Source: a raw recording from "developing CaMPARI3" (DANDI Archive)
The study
CaMPARI is a fluorescent calcium sensor that violet light converts permanently from green to red while calcium is high. Its fluorescence also dims reversibly when it binds calcium, the opposite sign to GCaMP. The authors expressed CaMPARI1 and candidate variants in mice with viral vectors and compared them by two-photon imaging of living visual cortex.

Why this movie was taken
It is one of many recordings testing variants. It shows CaMPARI1 variant 7, delivered by retro-orbital injection of a PHP.N-capsid virus, about 80 µm deep (from the recording's name), with 950 nm excitation. Visual stimulation was given, but its type and timing are not stored. Left: fluorescence at fixed contrast. Right: same area, fall below each pixel's 85th percentile in this clip, in noise units from 1 (black) to 37 (white). The clip lasts 59.6 s: 150 frames, 0.4 s apart, each averaging 12 raw frames, smoothed in time and space. It is a 172x172 px crop of a 512x512 field, enlarged 2-fold; crop and excerpt were chosen using the authors' traces, so not at random. Scale is not recorded. Motion and bleaching are uncorrected; movement, bleaching, stray light or vessel shadows can also show on the right. Faint flickering mottle is noise.

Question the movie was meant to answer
Does this variant's fluorescence change during visual stimulation, where and when, and do any changes look like neuronal calcium signals or like artefacts?

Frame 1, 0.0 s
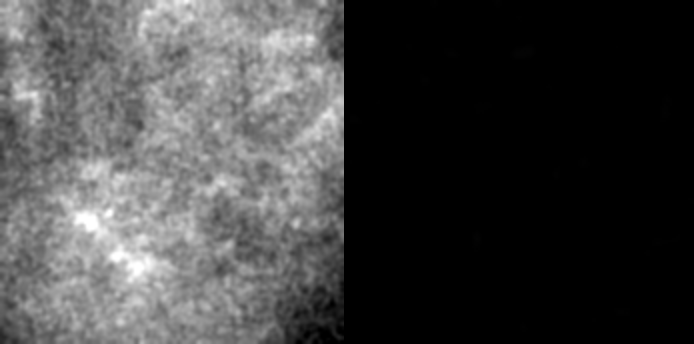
The tissue is the superficial visual cortex of a living mouse, about 80 µm down. In mouse cortex this depth is usually layer 1, a felt of axons and of apical dendrite tufts from deeper pyramidal cells, with few cell bodies. The labelling fits that: CaMPARI1 variant 7 gives a nearly continuous haze, as expected of neuropil too fine to resolve, with brighter streaks and an elongated pair of patches that are probably thicker dendrites or strongly expressing processes. No clear ring-shaped cell bodies stand out. The dark corner may lie under a surface vessel, which would absorb light, or may simply be poorly labelled.

When neurons fire or receive strong input, calcium enters through voltage-gated channels and synaptic receptors, then is pumped out and buffered. Calcium binding dims this sensor, so activity should appear as a transient fall in fluorescence that recovers, confined to a cell or process, or shared across neuropil if many fibres act together.

At present almost every pixel sits close to its own upper level, so the fall map is essentially black. This suggests low calcium throughout, the sensor's bright state, although bleaching could also make the earliest frames the brightest. Whether a stimulus is on is unknown.

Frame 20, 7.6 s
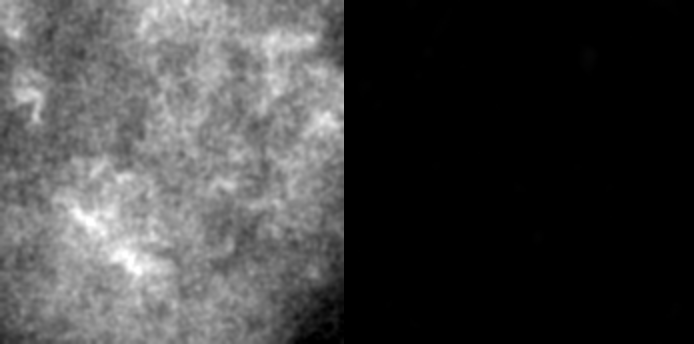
The neuropil shows no calcium response in these 7.6 s. No process or patch of haze dims and recovers, and the fall map stays black apart from faint spots that change place from frame to frame, as noise would. The sensor therefore remains mostly in its bright, low-calcium state. Either the cortex is between stimuli, or any activity is too sparse or brief to dim this variant detectably: a few spikes in scattered axons would be lost in haze that sums many fibres.

The elongated pair of patches and the hooked process near the opposite edge change slightly in outline but not consistently in brightness. That fits small brain movements bringing slightly different depths of these fibres into focus, rather than calcium.

Bleaching is still not excluded. With steady bleaching, roughly the first 9 s would lie above the 85th percentile anyway, so black here gives little information; a fall that later recovers would be more telling.

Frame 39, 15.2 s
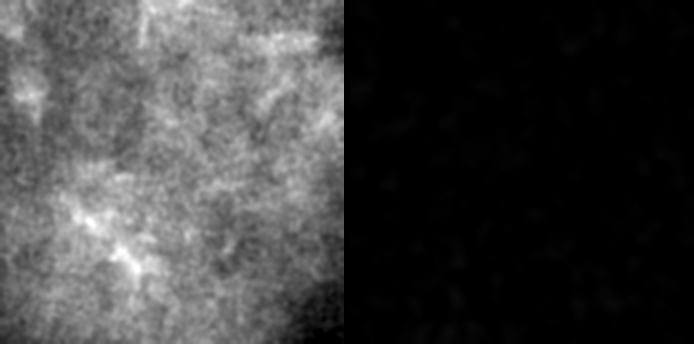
The neuropil still shows no convincing calcium response. No dendrite-like streak or patch of haze dims steadily, so most of the sensor probably remains in its bright, low-calcium state. From about 14 s the fall map carries slightly more faint speckle, scattered across the field and still near the bottom of its scale. It follows no process. It could be the first trace of a weak dimming shared by many fibres, but slow bleaching, a small focus drift or noise would look the same, and only its later course can separate them.

The clip is now past the first 9 s, and the map has stayed nearly black. Any bleaching so far is therefore small on this scale, though a drop of one or two noise units would hardly show.

Thin processes come and go, such as the tail below the hooked one and a short fibre at the opposite side of the dim zone by 15.2 s. This supports small movements of the tissue through the focal plane, since calcium should change a fibre's brightness without changing its outline.

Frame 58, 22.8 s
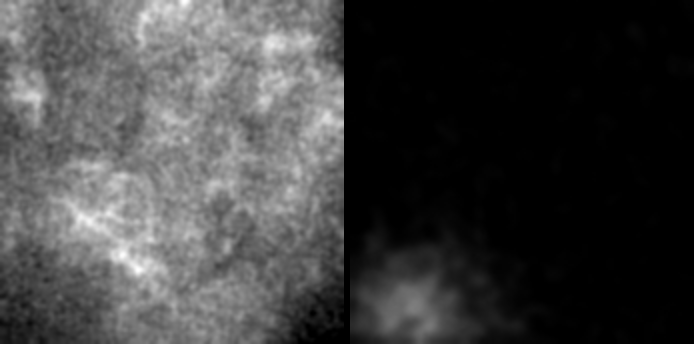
A patch of neuropil beyond the elongated pair, at the crop's edge, has dimmed, the first clear event of the clip. The fall starts at about 20.4 s, is steepest from 20.8 to 21.6 s, and has nearly levelled by 22.4 s. If the unlabelled-looking corner marks zero, the patch's core has lost about half its signal in 2 s, and by 22.8 s the fall map there reaches roughly mid-scale.

Dimming is the sign expected if calcium rises in this sensor. The patch is rounded and diffuse, following no single fibre, so if this is calcium, many axons and dendrites are probably active together. Most of the field stays near its upper level and the elongated pair keeps its place, which argues against bleaching, global light changes or a large tissue shift. However, the labelled fibres outside the patch begin a slight sideways slide as it dims, so local tissue movement is a live alternative, as is a local shadow from something overlying. Recovery and recurrence will be informative.

The faint speckle seen from 14 s was a dip of 1 to 2% shared by the whole field, and it had reversed by 22 s. It looks more like a small focus or light fluctuation than the start of this event.

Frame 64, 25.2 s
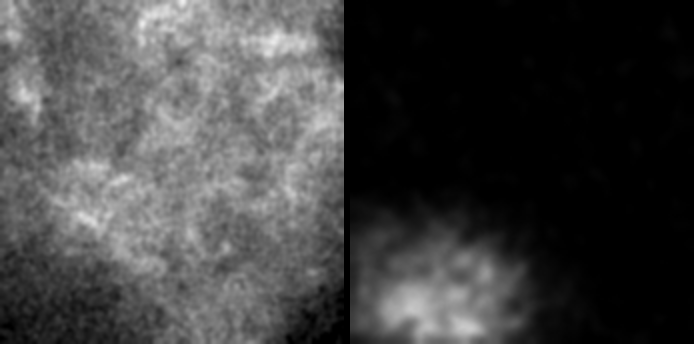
The dimming of this neuropil patch deepens and spreads, in two phases. From 22.8 to 24.0 s it changes little; from 24.4 s it grows quickly, and by 25.2 s a strong fall covers about twice the area it did at 22.8 s. It has now reached the elongated pair: the nearer patch loses about 40% of its signal and fades almost into the haze, while the farther one loses about 20% and keeps its position.

Calcium rising in successive volleys, recruiting neighbouring fibres, could produce such steps. However, bright processes and haze dim together behind a soft front, and the patch's core has lost about three quarters of its signal. Purified CaMPARI1 dims roughly six-fold between no calcium and saturation (PMC6202339), so so large a loss would need near-saturating calcium in most of the labelled fibres there at once. I therefore lean toward something blocking light or a local displacement of the tissue. The mottling inside the patch probably reflects uneven labelling. The rest of the field keeps its brightness, but its fibres go on sliding slightly sideways while the patch darkens, which favours movement. Nothing has recovered yet.

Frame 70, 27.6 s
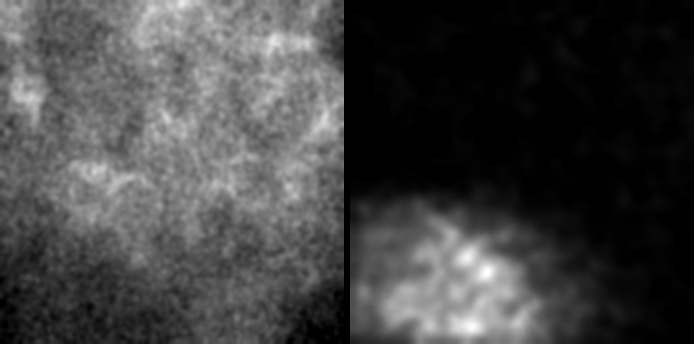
The dimming keeps deepening and advancing into the field, now about 7 s after its first hint, with no recovery. The original core levelled off at about 25.6 s, while the strongest fall has moved inward to where the nearer patch of the elongated pair lay. The farther patch, already fading at 25.2 s, loses most of its brightness by 27.6 s, its oblique shape emerging in the fall map by 26.8 s, and a weaker fall reaches into neighbouring haze.

The fall map reproduces the shapes of these bright fibres, so the mottling is largely an imprint of labelling that has been lost, rather than separately active cells.

Calcium rising fibre by fibre should leave some fibres bright, yet none inside the front visibly escapes. Outside it, the labelled fibres have slid together in one direction by about one-fiftieth of the pair's length since the dimming began, and short processes change outline, including one that becomes an arch beyond the farther patch. The tissue has therefore moved, probably in depth as well. Local tissue displacement now seems likelier than calcium; a shadow from above is possible, and a widespread, sustained calcium rise is not excluded.

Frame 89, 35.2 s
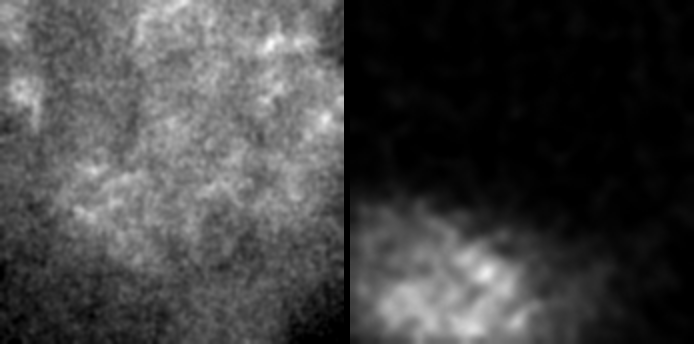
The dimmed neuropil has reached a plateau: after the fast advance up to 27.6 s its front creeps a little farther along the flank until about 29 s, then stays in almost the same place through 35.2 s. The patches of the elongated pair do not return, but along the line of the farther one a thin, sharp oblique process stands out at about 30.4 s and brightness there recovers by about a fifth of what was lost. The fall map otherwise keeps the same mottled pattern. Because that pattern mainly records the bright fibres that were lost, it is not evidence of ongoing activity in separate cells.

A calcium explanation would need nearly all labelled fibres there to stay loaded for about 8 s without visible waves or dropouts, or a slowly recovering sensor; purified CaMPARI1 releases calcium with a time constant of about 3.4 s (PMC6202339). A stepwise fall, then a hold, fits a lasting tissue displacement more easily, and a thin fibre appearing where two blobs lay suggests a slightly different depth of the tissue. A dilated overlying vessel remains possible, since arterioles can shade the cells beneath them (PMC12119086), but no vessel wall is visible here.

Outside the front, neuropil sits only about 2% lower than before the plateau, arguing against general bleaching. The fibres there keep their new, slightly shifted position and show no separable calcium response.

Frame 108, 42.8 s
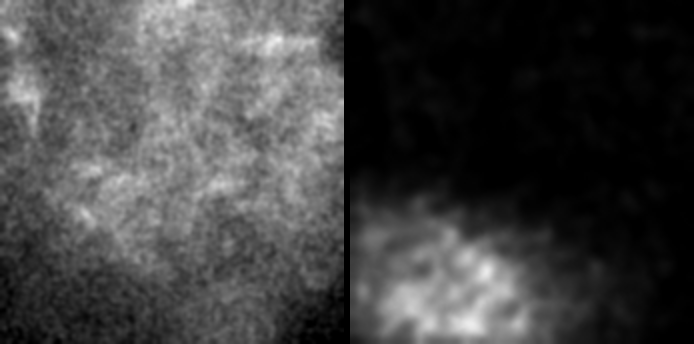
The dimmed neuropil holds its plateau, now about 22 s after the first hint of the fall. Its front stays in nearly the same place through 42.8 s, and the fall map repeats the same mottle with only slight flicker. The partial return along the farther patch of the elongated pair goes no further: its thin oblique process shows again at 42.4 s, but the nearer patch stays lost.

In other work, stimulus-evoked calcium in cortical neuropil usually rises and falls over seconds, and spreading depolarisation travels on at millimetres per minute (PMC5602748). A stalled, unvarying front fits neither well. Displaced tissue, or a lasting obstruction of light, remains likelier. The fibres outside the front have not slid back to where they lay before the dimming, which is what a lasting displacement would leave.

Outside the front, the hooked process regains a longer tail by 41.6 s, and a bright spot at the opposite edge weakens from 36.4 s without a matching local fall on the map. These probably reflect fibres shifting through focus, so no separate neuronal calcium response is evident.

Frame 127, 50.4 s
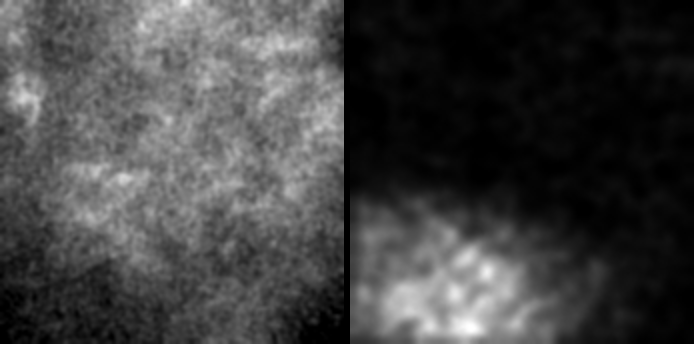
The dimmed neuropil stays dim, now about 30 s after the first hint, and the nearer patch of the elongated pair does not return. The main front holds its place. Between about 43.6 and 46.0 s the neuropil outside it also loses about 2%, almost evenly across the field, so the faint fall along the flank toward the poorly labelled corner is part of a shared change and not a new advance. A small further shift of the tissue accompanies it, so slight focus drift, perhaps with slow bleaching, explains it better than calcium.

The brightest spots of the fall map keep their positions throughout, as expected if they are an imprint of fibres lost earlier. Neurons firing independently should make such spots rise and fall separately. Displaced tissue or a fixed loss of light therefore still fits better than calcium, although very slow sensor recovery cannot be strictly excluded.

Outside the front, an oblique process blurs at 46.4 s and sharpens again by 48.0 s, while a small dark gap beside it comes and goes. Neither leaves a distinct fall on the map, so small focus shifts or noise explain them better than calcium in that fibre.

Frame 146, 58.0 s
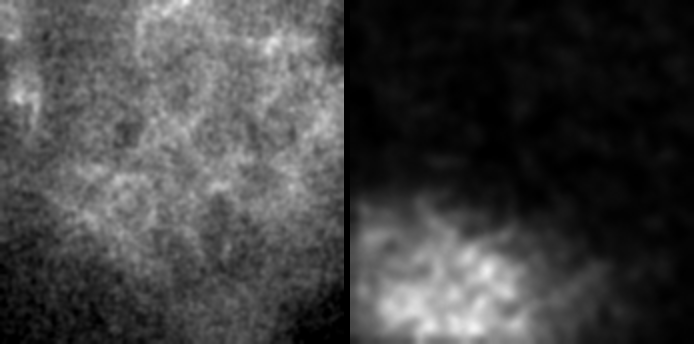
The dimmed neuropil stays dim to 58.0 s, nearly 38 s after the first hint, so no substantial recovery is seen in almost the whole clip. Its front holds, and the brightest spots of the fall map mostly keep their places. A weak oblique streak on the flank toward the poorly labelled corner comes and goes, within the flicker.

A calcium transient should have reversed by now unless calcium or the sensor stayed locked high. A plain shadow should leave the same fibres visible, only fainter. Instead the faint pattern left inside the dimmed area matches the earlier fibres poorly, and the thin oblique process seen again at 52.4 s has replaced the broad farther patch. Outside the front the fibre pattern is almost unchanged apart from its small sideways slide. This tips me toward tissue displaced locally from focus, probably with poorly labelled tissue in the core, though something overlying that both blocks and distorts light remains possible.

Outside the front, the gap beside the oblique process lengthens by 52.8 s, fades at 54.4 s and returns rounder without a fall on the map, which fits focus shifts. This neuropil has drifted only slightly below its upper level, so the crop shows no convincing neuronal response; weak or sparse activity could be missed.

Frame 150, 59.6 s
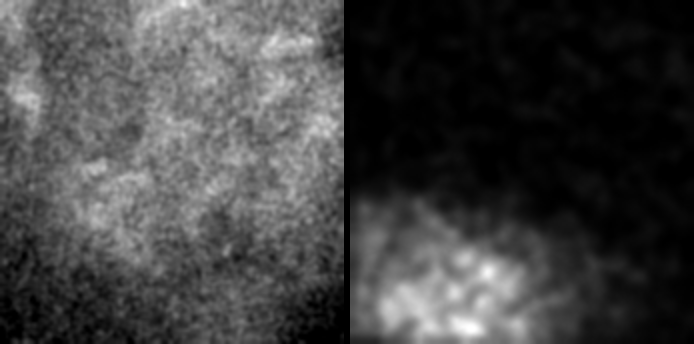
The dimmed neuropil ends the clip still dim, about 39 s after the first hint. Over the last second or so the fall weakens slightly, but the whole field brightens by about 2% at the same time and the fall map's spots hold their places. This is a shared fluctuation, not recovery of the lost fibres.

Permanent green-to-red conversion could also explain a lasting loss, but it needs violet light as well as calcium, and none is mentioned for this recording. Conversion also should not wipe out haze and fibres alike behind one soft front.

Outside the front, a bright spot beside the poorly labelled gap draws out into a short bar by 58.8 s without a fall on the map, again fitting a small focus shift.

Overall, this crop shows one large, sustained dimming that began near 20 s together with a small, lasting slide of the labelled tissue. It looks more like displaced tissue, or possibly something overlying, than neuronal calcium. It therefore gives no convincing evidence that the variant reported visual activity here, though weak responses could be hidden and stimulus timing is unknown.

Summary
CaMPARI1 variant 7 labels a dense felt of axons and dendrites in superficial visual cortex. Calcium entering active neurons should dim the sensor, and brightness should return as calcium is cleared. For about 20 s the neuropil stayed near its upper fluorescence level, with no response separable from noise, slow drift or small focus shifts. A patch of neuropil at the crop's edge then dimmed in two steps, from about 20.4 to 22.4 s and from 24.0 to about 28 s, as the loss spread inward over the elongated pair of bright patches. Bright fibres and haze faded together behind a soft front, and the core lost about three quarters of its signal. From about 29 s to 59.6 s the front stayed put; only a thin process showed again along the farther patch. Labelled fibres outside the front slid slightly sideways as the dimming began and did not slide back. The remaining neuropil lost only about 6% of its recorded intensity over the clip, so bleaching was small. Tissue displaced locally from focus explains the event better than neuronal calcium. A shadow from something overlying, such as a vessel, is possible, and neither cause was seen directly.

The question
The movie answers partly. Fluorescence does change: neuropil in one region dims from about 20 to 28 s and stays dim (22.8, 27.6, 50.4 and 59.6 s). The sign fits calcium, but the nearly complete loss of fibres and haze, the accompanying tissue movement, the fixed front and the lack of recovery over more than 30 s look more like an artefact. Purified CaMPARI1 releases calcium with a time constant of about 3.4 s (PMC6202339), and in another recording of this variant a ring-shaped cell body dims and recovers within about 6 s, as a calcium signal should. Sustained calcium is not strictly excluded. Elsewhere no fibre or patch dims and recovers convincingly. Without stimulus times, the change cannot be linked to vision, and weak responses could be hidden. One crop chosen non-randomly cannot show that the variant fails.

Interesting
1. The dimming and a sideways slide of the surrounding fibres begin together near 20 s, and neither reverses. The cortex may have shifted under the window, perhaps after a body movement, carrying labelled tissue out of focus. Moderate confidence in movement, low in its trigger. A calcium-insensitive red fluorophore in the same neurons, with filled vessels, would test it: displacement should dim both neuronal signals, and a vessel shadow should also follow vessel diameter.

2. The elongated pair, two blobs at 0.0 s, looks like a thin, nearly continuous process at 15.2 and 22.8 s, and after the loss a thin oblique line shows along the farther patch at 30.4, 42.4 and 52.4 s. It may be one dendrite or axon crossing the focal plane. The pattern left inside the dimmed area also matches the earlier fibres poorly, unlike a simple shadow. Moderate confidence in a focus change, low in its cause. Fast volumetric imaging would show whether the process moved to another depth.

3. Neuropil outside the front shows only fluctuations of 1 to 2% and a slow decline. Activity may be sparse, or this variant's response too small for haze that sums many fibres. Low confidence. Repeated, timed stimuli with a co-expressed red calcium indicator would distinguish these.

